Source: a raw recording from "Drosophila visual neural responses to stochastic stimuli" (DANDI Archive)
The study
The authors altered ion channel expression in single cell types of the fly motion-detection circuit and imaged neurons while living flies viewed visual stimuli. T4 (light edges) and T5 (dark edges) are direction-selective; T4 receives excitation from Mi1 and Tm3 and inhibition from Mi4 and CT1.

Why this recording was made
It is one of many, covering manipulated flies and genetic controls, and was not chosen for what it shows; it may be uneventful. This female fly overexpresses the potassium channel slowpoke in Tm3. GCaMP6f in T4 and T5 brightens as calcium rises. Left: fluorescence, fixed contrast. Right: change from baseline (dF/F against each pixel's 25th percentile in this clip, dim pixels damped), black -28.6%, white +433.6%. The clip covers 0 to 59.69 s in 195 frames, each averaging 4 raw frames (about 0.31 s, using the stated 13 Hz; the file's header also says 3 Hz, taken as an error). It is the first 780 of 12762 raw frames. Stimulus content and times and the scale are not stored. Frames appear already motion-corrected, so black margins or jumps can occur; horizontal stripes or uniform flicker are probably stray stimulus light. Lightly smoothed; the view may be rotated or mirrored. No structures are labelled.

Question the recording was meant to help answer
Does changing the ion channels of one input cell type affect T4 and T5 responses to visual motion, including their speed tuning, and if so how?

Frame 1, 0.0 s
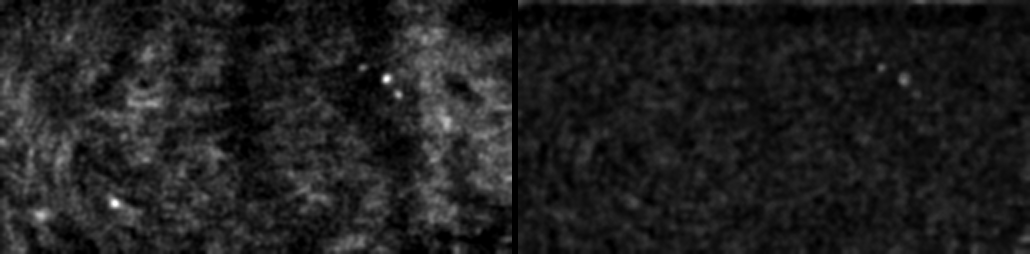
T4 and T5 neurons are near their resting calcium level as the clip opens: fluorescence is dim and grainy, and dF/F is low and almost uniform, including in the close-up. Only a cluster of small bright puncta, in a dark gap beside the brighter band, sits modestly above baseline. These may be neurite cross-sections or swellings with more calcium or more indicator; a single frame cannot tell.

Because only T4 and T5 carry GCaMP6f, each band is part of these cells. The two dimmer bands beside the margin fibres are probably lobula plate, holding axon terminals. The brighter band, broken by round dark holes like nuclei, is probably their cell bodies, which lie in the lobula plate cortex; T4 dendrites are in medulla layer 10 and T5 dendrites in lobula layer 1 [PMC6797552]. The four lobula plate layers are sorted by preferred direction [PMC5582866]. T4 computes direction by combining Mi1 and Tm3 excitation with spatially offset inhibition from Mi4 and CT1.

Tm3 itself is invisible here. Its extra slowpoke, a calcium-activated potassium channel, should hasten repolarization, perhaps making its output to T4 briefer or weaker. The experiment asks whether this shifts T4 speed tuning; T5, driven mainly by other inputs, offers a partial internal comparison. Quiet here could mean no effective stimulus yet, not impaired responsiveness.

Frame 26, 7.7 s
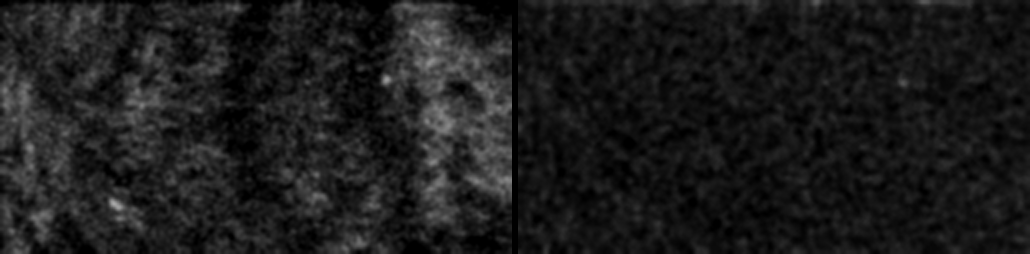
T4 and T5 neurons stay near resting calcium for these first 7.7 s: dF/F remains low and patternless across the neuropil bands, with no wave or layer-restricted rise that would suggest a direction-selective response.

Only the small puncta change. Those in the dark gap beside the brighter band fade unevenly over several seconds until one faint spot remains, and the separate punctum on the far side of the neuropil holds until about 6.5 s, then looks dimmer and elongated. GCaMP6f usually decays within about a second, so this slow loss is not the tail of one brief response. Calcium could be falling slowly in these neurites, but small focal drift is at least as likely, since fine neuropil texture shifts too while the bright band keeps its intensity. The puncta's earlier elevation above baseline may therefore partly reflect focus.

Without stimulus times, this quiet says nothing yet about slowpoke in Tm3.

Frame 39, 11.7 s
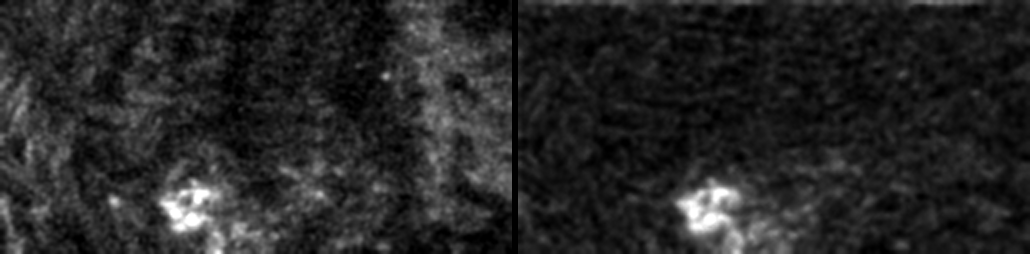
T4 or T5 neurites now show the first clear calcium rises, at several sites in succession near the limit of the imaged area. A small spot at that limit appears at 9.2 s. A thin, branched process at one end of the dark gap beside the brighter band lights up at 9.5 to 9.8 s, a neighbouring spot joins by 10.5 s and is strongest at 10.8 s, and both are fading by 11.1 s. At 11.4 s a strong ring of lobes appears where the first spot was. By 11.7 s a lobed cluster beside it, nearer the margin fibres, is near the top of the dF/F range, while the ring has weakened.

This speed fits GCaMP6f reporting strong calcium entry, and the step from ring to cluster suggests that neighbouring cells are recruited in turn. The fixed puncta stay put, so a focus jump is unlikely to explain it.

A uniform background, as strong where there is little label, has been rising since about 9 s and is probably stray light from a brightening display. Other flies of the dataset also respond within about 2 s of this moment, so visual drive is far likelier than spontaneous activity. Tm3 slowpoke has not silenced all responses.

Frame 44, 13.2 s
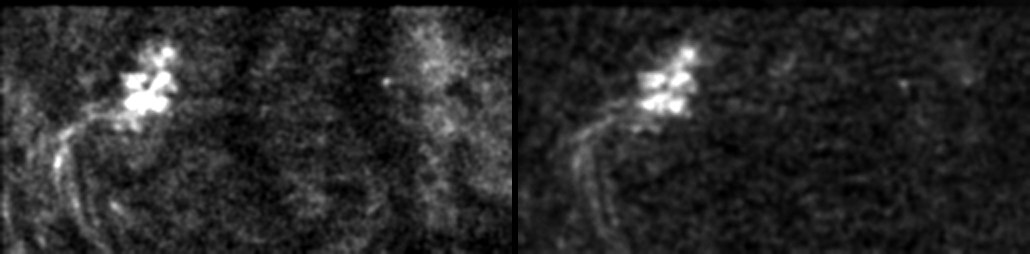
T4 or T5 neurons now respond in sequence: the ring and cluster seen at 11.4 to 11.7 s prove to be the start of a sweep of calcium activity across the neuropil. The active patch moves toward the fibre-lined margin by 12.3 s, then along the neuropil beside it. New lobes light ahead while those behind usually fall to half within about 0.6 s, so successive terminals are probably responding. The resting punctum barely shifts, ruling out tissue movement as the cause.

Thin parallel neurites along the margin join from 12.0 s, and by 13.2 s an active curved fibre runs to the patch. These are probably axons feeding active terminals. Calcium spread within one axon would be much faster, so neighbouring axons were likely recruited in turn.

An edge crossing the retinotopic map explains this better than spontaneous firing. The background keeps rising through these frames, so the display is probably brightening, and a light edge would drive T4 rather than T5. If so, T4 responds strongly here despite extra slowpoke in its Tm3 input.

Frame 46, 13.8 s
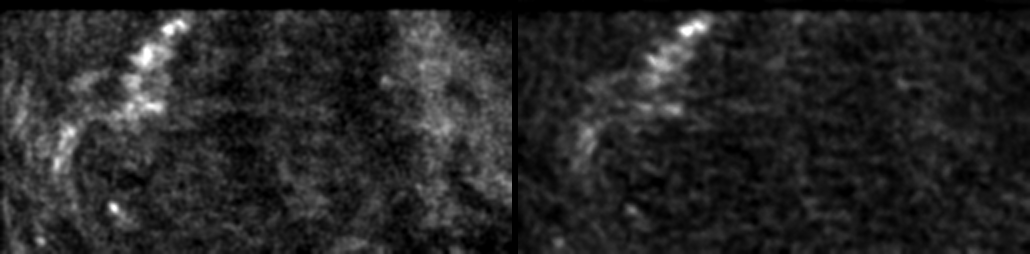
T4 or T5 neurons keep relaying the calcium sweep along the same narrow strip of neuropil. New lobes light ahead at 13.5 s, and by 13.8 s the leading pair, at the limit of the imaged area, is the most active part. The lobes behind dim roughly in order, though those nearest the curved fibres still glow after 0.6 s. GCaMP6f's own decay could account for this tail after calcium entry stops.

The strip is the one closest to the margin fibres, as expected for axon terminals in one lobula plate layer. If the fibres come from the chiasm and the brighter band is the cell body cortex, this would be layer 1, which in other work prefers front-to-back motion [PMC5582866]. The curved fibres strengthen near the bend at 13.5 s, then fade, leaving a short active segment as others perhaps take over. A faint process, clearest at 13.5 s, extends from the opposite side of the patch, possibly an axon or cell-body fibre crossing the layers.

The orderly progression strengthens the moving-edge reading, but one speed cannot show whether Tm3 slowpoke alters tuning.

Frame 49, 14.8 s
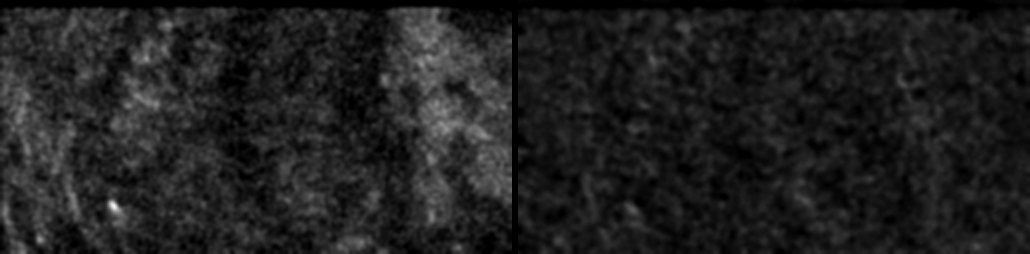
The T4 or T5 neurons return to resting calcium as the sweep ends, and they recover in roughly the order they were recruited. By 14.2 s the older lobes near the curved fibres have mostly faded, while the leading pair stays strong. That pair weakens sharply by 14.5 s and is near baseline at 14.8 s.

The resting punctum blurs at 14.2 and 14.5 s, suggesting a brief focal shift that may exaggerate the early dimming. It is sharp again at 14.8 s while the lobes stay dark, so their calcium signal has truly decayed. A punctum beside the opposite band brightens only at 14.5 s, probably through the same shift.

Loss within about 1 s fits calcium clearance plus GCaMP6f decay once drive stops, with no sustained firing. The stimulus may have ended or moved on to cells outside the imaged area. This decay cannot be attributed to Tm3 slowpoke without a control.

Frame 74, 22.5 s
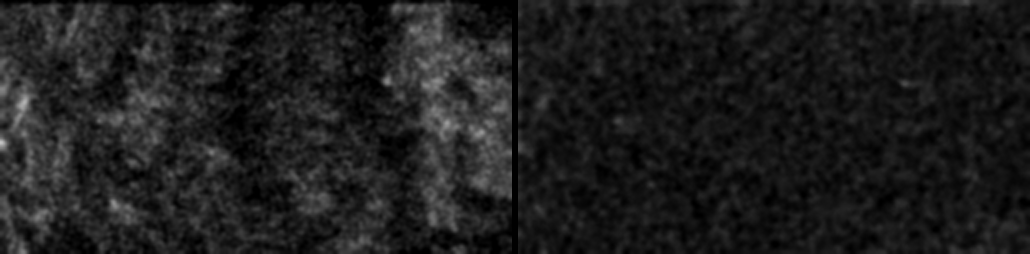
T4 and T5 neurons stay near resting calcium after the sweep. No lobe or axon in the strip that responded shows a clear new rise, and dF/F is low and patternless throughout. A second sweep as long as the first, about 3 s, should have been caught, though a subsecond response in a few cells could have been missed.

Only the fine neurites vary. A fibre in the bundle at the neuropil margin stands out at 17.2 s, weakens, then sharpens again at 22.5 s, barely registering in dF/F. The resting punctum is weak at both moments but brighter at 21.2 s. Such opposite changes suggest that small focal shifts bring different neurites into view, supporting the focus explanation for the earlier puncta fading; weak calcium activity in the fibre remains possible.

The cells therefore show no sustained after-activity. Probably no effective stimulus is crossing their receptive fields, so this silence cannot be credited to slowpoke in Tm3.

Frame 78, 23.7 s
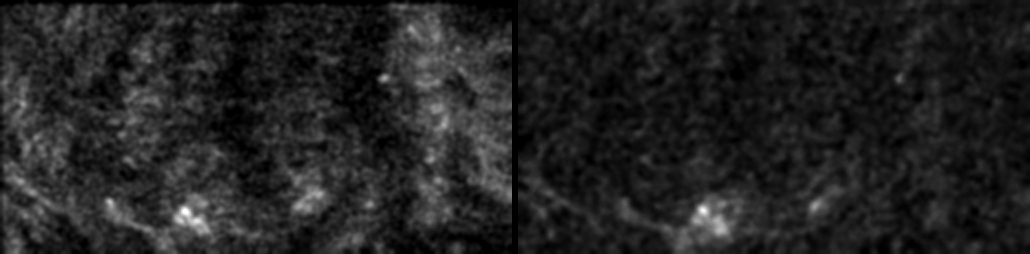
T4 or T5 neurons become active again after about 9 s of quiet, this time at two sites almost together. Thin fibres at the neuropil margin rise faintly at 23.1 s and extend further by 23.4 s. At 23.7 s a lobed cluster flares close to where they lead, and a weaker patch lights in the next band, beyond a dark gap. The cluster goes from near baseline to strong dF/F within one frame, while the resting punctum stays in place, so this is calcium entry rather than tissue movement.

The fibres are probably axons and the lobes their terminals. A lead of about 0.3 to 0.6 s is too long for conduction along one axon; neighbouring cells with terminals out of plane may have responded first, or a focal shift may have exposed the fibres early.

If the bands are lobula plate layers, subtypes with different preferred directions are active together, as a flash or an edge might cause. One frame cannot show whether this becomes a sweep, and Tm3 slowpoke's effect remains untested.

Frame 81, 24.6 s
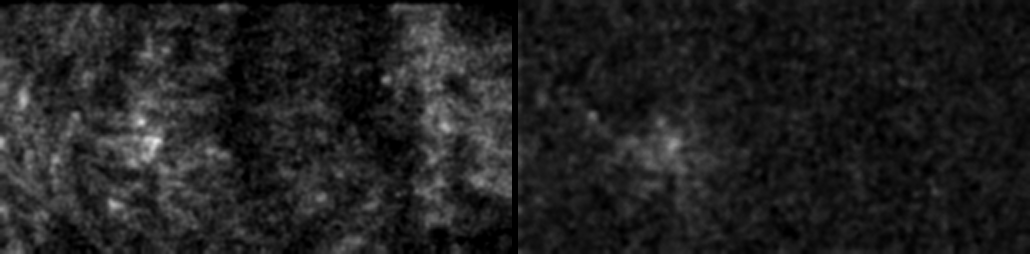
T4 or T5 neurons now carry a second calcium sweep that retraces the first: it starts at nearly the same site, stays in the same strip and moves the same way, toward the fibre-lined margin and then along it. The cluster that flared at 23.7 s gives way at 24.0 s to a ring of activity farther along, with a weak patch ahead. By 24.3 s a branched group beyond the ring is strongest, and by 24.6 s only a weak, still more distant patch remains. The resting punctum stays in place, so successive neurites are being recruited rather than tissue moving.

The ring's dark core keeps its position at 24.3 s. It may be an unlabelled neurite wrapped by active terminals, perhaps a tangential-cell dendrite if this is lobula plate, or simply a gap.

The patch in the next band is near baseline by 24.0 s and shows no matching sweep. Repeating one path in one strip favours a second edge moving in the same direction over a flash. The weakening could mean the stimulus is ending or drive is falling; slowpoke's contribution remains unknown.

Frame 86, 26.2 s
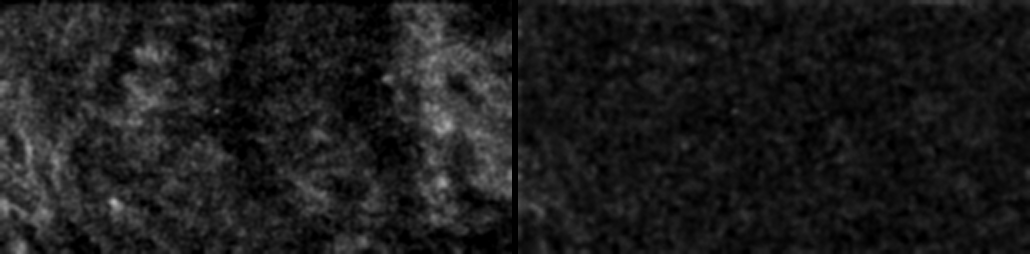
The T4 or T5 neurons carry the second sweep further, so the weakening at 24.6 s was not its end. Activity continues along the strip the first sweep used, in the same direction: at 24.9 s a chain of small lobes lights ahead of the earlier group, at 25.2 s its leading part is strongest, and at 25.5 s the farthest lobes join while the signal is already breaking up. By 26.2 s dF/F is near baseline. The resting punctum holds its position, so neighbouring terminals were probably recruited in turn. A separate punctum nearer the margin peaks at 24.9 to 25.2 s and is gone by 25.8 s, probably an axon of the active cells in cross-section.

The background has meanwhile fallen from about 20 s to its level before the first sweep. A darkening display suggests a dark edge, so these are probably T5 terminals sharing a layer, and a preferred direction, with the T4 terminals of the first sweep.

This response covers about a quarter of the first one's area. Other flies, including a control, also respond less to this second stimulus, so the difference cannot be credited to slowpoke in Tm3.

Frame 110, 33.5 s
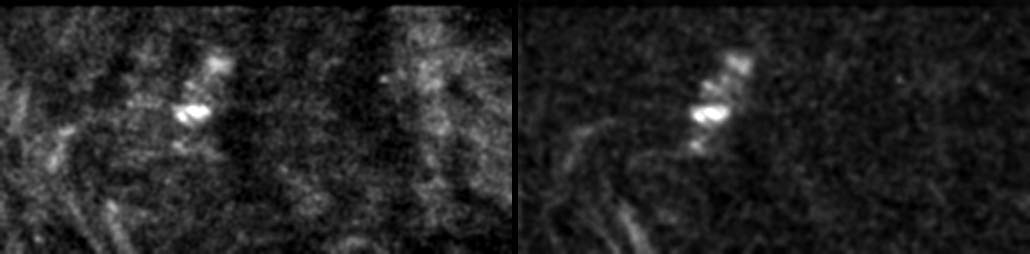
T4 or T5 neurons respond a third time after roughly 6 to 7 s near resting calcium, starting from the end of the neuropil where the earlier sweeps finished. A faint spot at the limit of the imaged area appears at 32.6 s, and by 33.2 to 33.5 s a chain of lobes rises to strong dF/F in the fibre-side neuropil, along its edge with the dark gap. The paired lobes in the middle are brightest. This strip lies beside the earlier one, one step farther from the fibres, so another lobula plate layer is probably responding.

Curved and parallel fibres at the margin are also active, and a faint process runs from their direction toward the lowest lobe, supporting the view that axons feed these terminals. The resting punctum now appears as the end of an elongated fibre, so it may be part of this bundle, although a slight focal shift could add to the fibres' rise. It could not produce the lobes.

The opposite band stays quiet. Onsets roughly 10 to 12 s apart suggest repeated stimuli, and a different layer and starting end would fit motion in another direction. What Tm3 slowpoke changes remains open.

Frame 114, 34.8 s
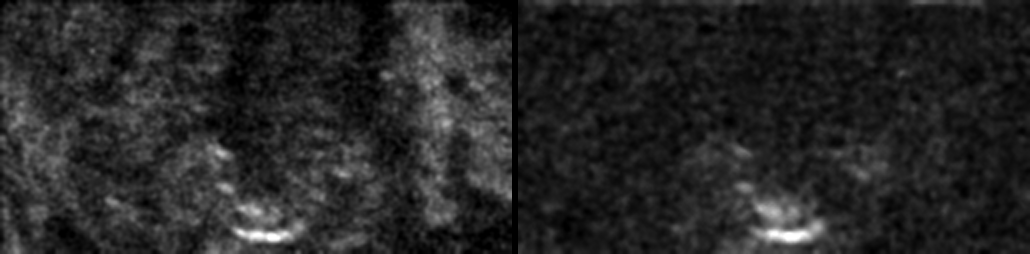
T4 or T5 neurons turn the third response into a sweep that runs the opposite way to the first two, one group after another along the neuropil's edge with the dark gap. The lobes active at 33.5 s give way to a compact cluster farther along by 33.8 s, then to a broader, stronger one at 34.2 s. By 34.5 s two small lobes lead, and at 34.8 s activity reaches a thin curved strand across the end of the gap, while earlier lobes have mostly faded. Neighbouring strips carrying opposite sweeps fit lobula plate layers 1 and 2, known from other work to prefer opposite horizontal directions [PMC5582866].

Labelled puncta beside the margin fibres change over the same period: the fibre peaks near 33.8 s, then puncta nearer the neuropil take over and fade. They are probably successive axons feeding successive terminals. A weak patch also rises across the gap at 34.5 to 34.8 s, so drive is not confined to one band.

The background has risen again with this sweep, so the display is probably brightening and these are probably T4 terminals. Tm3 slowpoke's effect on their tuning remains unresolved.

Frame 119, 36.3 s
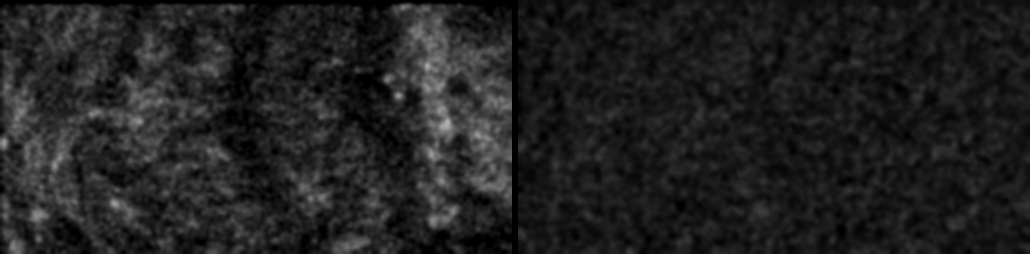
The T4 or T5 neurons end the third sweep and return to resting calcium within about 1 s. The curved strand that led at 34.8 s falls sharply by 35.1 s and breaks into separate beads, favouring a row of boutons over one evenly active neurite. Only faint patches remain farther along at 35.4 s and beside the end of the gap at 35.7 s, and by 36.0 s dF/F is near baseline. These traces could be weakly recruited neighbours, but are too faint to extend the sweep with confidence.

The patch across the gap at 34.8 s is gone by 35.1 s, so the opposite side was engaged only briefly. Margin fibres and puncta beside the brighter band sharpen without a matching dF/F rise, pointing to a small tissue or focal shift that may exaggerate the strand's fast loss.

The background stays high while the cells fall silent, so the display is probably still bright but no longer moving. T4 follows the passing edge rather than steady brightness. As after the first sweep, no activity persists, but slowpoke's part needs control flies.

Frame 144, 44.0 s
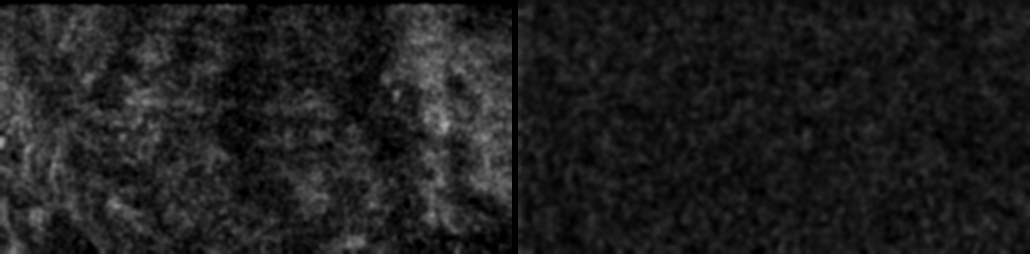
T4 and T5 neurons stay near resting calcium for about 8 s after the third sweep. The only change in the neuropil is a faint patch and a curved fibre near the margin from 36.9 to 38.2 s, far weaker than any sweep and followed by no neighbours. It could be weak activity in one or two cells or a fibre drifting into focus. Otherwise dF/F is low and patternless in both bands.

A punctum at the outer edge of the margin fibres is bright at 37.5 and 40.0 s but not at 38.8 s, when a different spot near the fibres stands out instead. Changes along the frame edge accompany this, so tissue shift probably explains it better than calcium entry.

The background stays high throughout, so the display is probably bright but still, and these motion detectors ignore it. The earlier quiet gaps lasted roughly 6 and 8 s, so this one fits a pause between moving stimuli. It gives no sign of response fatigue or of silencing through Tm3 slowpoke. Whether a fourth response follows will test the apparent repetition.

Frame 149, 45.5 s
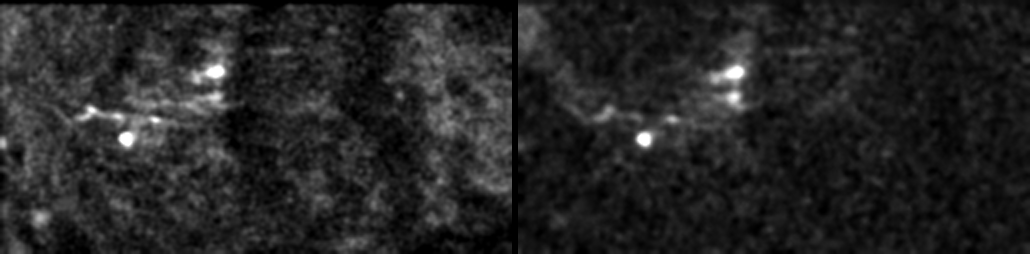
T4 or T5 neurons respond a fourth time after about 9 s of quiet, so the repetition holds, with onsets roughly 9 to 12 s apart. Activity begins faintly at 44.9 s at one end of the neuropil's edge with the dark gap. By 45.2 s it has moved along that edge, and by 45.5 s two lobes are strongly active, the start of another ordered recruitment.

A thin branched process running from the margin fibres to these lobes brightens from 45.2 s as they do. This is the clearest support so far that the fibres are axons and the lobes their terminals, though overlapping neurites of several cells could look the same. A round spot beside the process rises in step and is probably another axon in cross-section or a swelling.

The neuropil across the gap shows only faint streaks, so strong drive remains local. Responses recur without obvious fatigue despite Tm3 slowpoke, but tuning remains untested.

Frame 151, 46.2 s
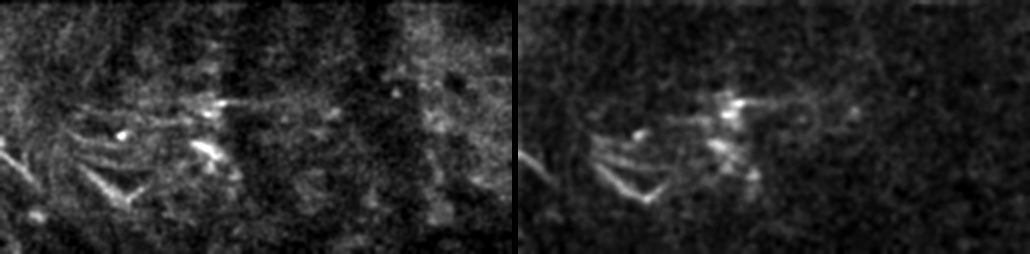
T4 or T5 neurons turn the fourth response into a sweep along the neuropil's edge with the dark gap, and fibres at the margin are recruited in the same order. The lobe strongest at 45.5 s fades by 45.8 s as its neighbours farther along brighten. By 46.2 s an elongated lobe and a weaker one beyond it lead. Over the same frames activity passes from the branched process to the next parallel fibres, then to a sharply bent one that is strongest at 46.2 s, with its short arm pointing toward the newly active lobes. The round spot beside the first process holds at 45.8 s, then fades.

This matched order suggests neighbouring axons feed neighbouring terminals, preserving the retinotopic map, although full fibre-to-lobe paths are not visible. A thin process also extends across the gap from the lobes, perhaps a neurite serving both bands, but activity beyond stays weak. The repeatable progression favours a moving stimulus; it gives no measure of how slowpoke in Tm3 affects speed tuning.

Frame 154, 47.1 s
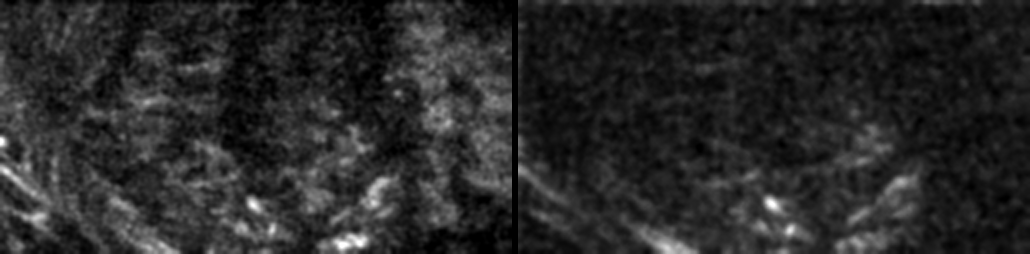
T4 or T5 neurons now carry the fourth sweep in two neuropil bands at once, one on each side of the dark gap, and both fronts move the same way as the third sweep. At 46.5 s the fibre-side lobes peak, and three lobes across the gap rise strongly from near baseline. By 46.8 s activity has passed to separate lobes farther along the first band and to a curved chain in the second. By 47.1 s both groups are fading while an elongated strand and a cluster lead the second band. Margin fibres are recruited farther along in step, and the resting punctum stays put, ruling out tissue movement.

The process crossing the gap at 46.2 s pointed toward the lobes that lit next, so it may be an axon passing the nearer layers to reach a deeper one. The second band would then hold terminals of another subtype, partly driven by the same edge, as motion between two preferred directions could do.

The band beyond the puncta stays quiet; it is probably cell bodies, where calcium signals may be small, so its silence says little about selectivity. Slowpoke's effect is still unmeasured.

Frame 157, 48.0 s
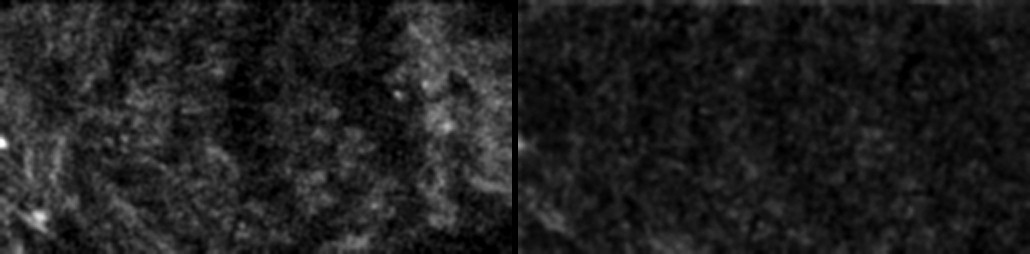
The T4 or T5 neurons end the fourth sweep and are close to resting calcium within about 1 s, again recovering roughly in the order they were recruited. By 47.4 s the fibre-side lobes and the elongated strand have mostly faded, while the last-recruited cluster, at the limit of the imaged area, stays strong. It shrinks to a spot by 47.7 s and is faint by 48.0 s, so activity may simply have moved on to cells out of view.

At the margin, the fibres active at 47.1 s dim and an outer parallel one takes over at 47.4 s, fading more slowly through 48.0 s. It may be the axon of a late-recruited cell. A brief focal shift at 47.4 s, when an edge punctum dims and then returns, may exaggerate the first drop, but the lobes stay dark afterwards.

All four sweeps now end without sustained activity. That fits drive ceasing or leaving, with normal calcium clearance; any shortening by Tm3 slowpoke would need controls.

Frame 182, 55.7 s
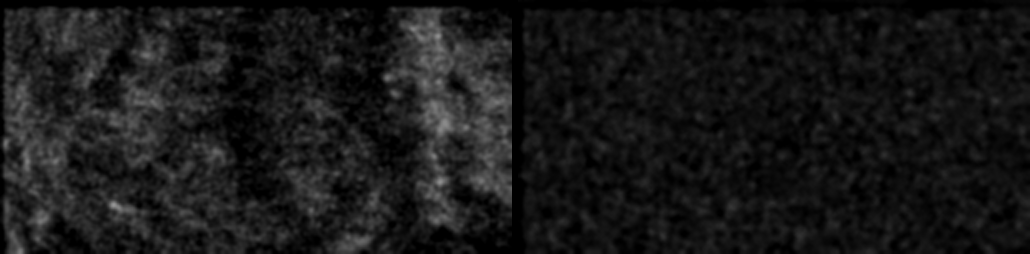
T4 and T5 neurons return to rest after the fourth sweep and stay there for almost 8 s. The outer margin fibre's residual signal is gone by 50.5 s, completing its slow decay, and dF/F is low and patternless in both bands by 55.7 s. Another sweep lasting 2 to 3 s should have been caught.

One small lobe at the neuropil's edge with the dark gap rises weakly at 49.2 s and is gone by 50.5 s. No neighbours follow it, so it is probably a spontaneous or weakly driven calcium event in one terminal, though a focal change could also expose it. At 55.7 s a short segment of margin fibre, faintly visible since 51.7 s, stands out, but without a clear dF/F rise and during a frame shift, so it is not secure evidence of a fifth response.

The background has fallen since the fourth sweep and stays low from about 50 s, so the display has probably darkened. That makes the fourth sweep a likely T5 response to a dark edge, moving the same way as the light edge of the third. Silence on a still, dark display implies neither fatigue nor suppression by Tm3 slowpoke.

